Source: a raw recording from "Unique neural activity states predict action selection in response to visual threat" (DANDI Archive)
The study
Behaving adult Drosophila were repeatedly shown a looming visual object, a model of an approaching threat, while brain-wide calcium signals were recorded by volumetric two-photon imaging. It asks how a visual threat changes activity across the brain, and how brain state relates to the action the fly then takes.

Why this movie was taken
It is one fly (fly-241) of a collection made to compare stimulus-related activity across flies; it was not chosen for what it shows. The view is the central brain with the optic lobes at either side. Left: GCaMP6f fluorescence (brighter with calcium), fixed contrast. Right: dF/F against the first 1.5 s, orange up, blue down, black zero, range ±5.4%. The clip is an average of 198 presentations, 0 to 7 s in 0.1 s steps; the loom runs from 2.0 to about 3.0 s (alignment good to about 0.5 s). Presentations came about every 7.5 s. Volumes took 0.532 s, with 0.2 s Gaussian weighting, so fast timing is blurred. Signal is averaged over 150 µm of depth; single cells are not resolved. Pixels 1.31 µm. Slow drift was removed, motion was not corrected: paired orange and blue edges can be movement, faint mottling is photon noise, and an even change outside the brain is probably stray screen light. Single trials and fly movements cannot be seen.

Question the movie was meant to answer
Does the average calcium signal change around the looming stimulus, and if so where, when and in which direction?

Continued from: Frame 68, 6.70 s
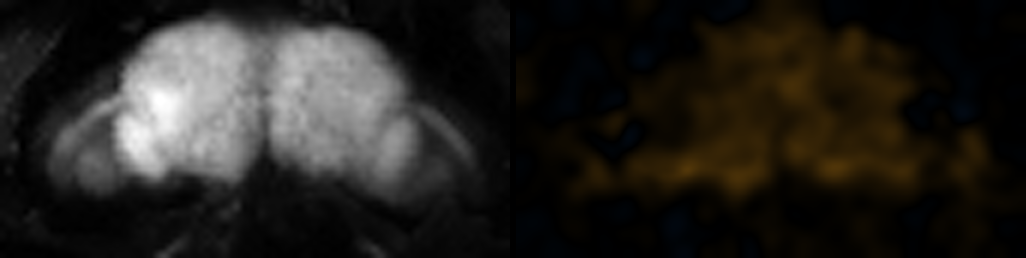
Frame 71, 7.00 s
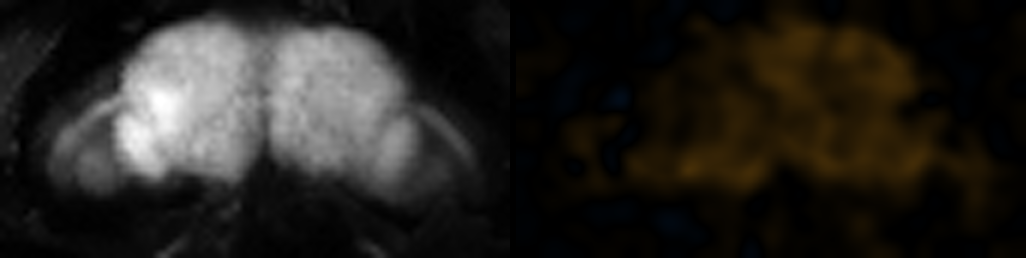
The late diffuse elevation is no longer simply subsiding: between 6.70 and 7.00 s it shifts toward the hemisphere opposite the brightest resting region. There, dorsal and dorsolateral neuropil regains what it had just lost, from about 0.7% to 1%, while dorsal neuropil in the brighter half thins and the ventral band softens. Both halves had been declining at 6.70 s, so only one has reversed. Uneven arousal- or movement-related activity could produce this, as could slow drift or a slight tilt of the brain in depth.

The lateral foci do not stand out: the one on the rising side reaches about 0.8%, no more than the neuropil around it, so renewed visual drive is unlikely. The asymmetry matches the clip's opening, about half a second later in the cycle. Since successive presentations follow directly, some resemblance is expected of any slow signal, neural or not.

Overall, the loom evoked a brief, strong, bilateral calcium rise in lateral visual territory and adjoining central brain. The weaker late elevation is less securely neural, and its cause remains unresolved.

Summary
Looming-sensitive visual neurons convey an expanding threat from the optic lobes to lateral central brain, where, from other work, escape-promoting descending neurons receive it. In this average, calcium begins slightly elevated and subsides, with a deficit of up to about 0.8% in one hemisphere near 1.5 s that is recovering by nominal loom onset. From 2.5 to 2.7 s, lateral foci at the optic lobe–central brain borders activate on both sides, almost together with adjoining central neuropil. These foci fit the lobula or optic glomeruli. By 2.9 to 3.1 s they exceed the 5.4% display limit of the change map, and fluorescence puts both near 8%, while the dorsal midline stays near baseline ("dorsal" being the rounded margin away from the optic lobes; the viewing axis is not stated).

After expansion ends, activity falls quickly opposite the brightest resting region and more slowly, with a shoulder, in the other hemisphere. The response has effectively ended by 4.3 to 4.6 s. Loss of drive explains the fast side; the shoulder hints at weak lingering activity. A diffuse elevation of about 1% then builds in central brain and one optic lobe, levels off near 6.1 to 6.3 s, and partly fades and redistributes by 7.0 s. Its cause is unresolved.

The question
Yes: average calcium clearly rises around the loom. Frames from 2.5 to 3.4 s show a bilateral increase in lateral visual territory, adjoining central neuropil and both optic lobes. It peaks at 3.0 to 3.1 s and decays by about 4.3 s. Its compact, mirrored pattern argues against stray light or sideways movement. In four other flies averaged the same way, a lateral rise also peaks at 3.0 to 3.1 s, though not equally on both sides. Small, patchy decreases at 3.7 to 4.3 s are weak evidence of suppression. The late rise, 4.6 to 7.0 s, is less securely neural: it is only slightly larger than the unexplained pre-loom swing, and a shift of about 0.1 µm probably sharpens its ventral rim. In the other flies its size and time differ, and in one it is absent.

The movie therefore answers whether, where and in which direction clearly at regional scale, but when only partly, given blurring and 0.5 s alignment uncertainty. It cannot identify cells or separate visual from movement-related activity.

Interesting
First, the hemisphere opposite the brightest resting region empties about 0.2 s sooner (half-fall near 3.3 to 3.4 s against 3.5 to 3.55 s), although both rise within about 0.05 s of each other and the foci peak alike. Termination may differ between sides. I am confident of the difference, but not that it is neural: head tilt could offset sampling. Other flies also show sides that differ, not always in this direction. The apparent inequality of the optic lobes is mostly the map's damping of dim tissue. Plane-by-plane timing and mirrored looms would test this.

Second, the diffuse pattern at 7.00 s resembles that at 0.00 s, about half a second later in the cycle. Presentations follow one another, so this is one slow signal spanning the join rather than independent evidence that arousal carries over. Confidence is good for the resemblance and low for the cause. Longer, randomised intervals, omitted looms, a calcium-insensitive fluorophore and behavioural tracking would help.

Third, central neuropil rises almost with the lateral foci and in proportion to them, perhaps reflecting rapid visual relay or movement-related recruitment. The near-coincidence is clear, but the order is hidden by blurring. Faster single-plane imaging, silencing LC4 or LPLC2, and separating trials with and without movement could distinguish these.

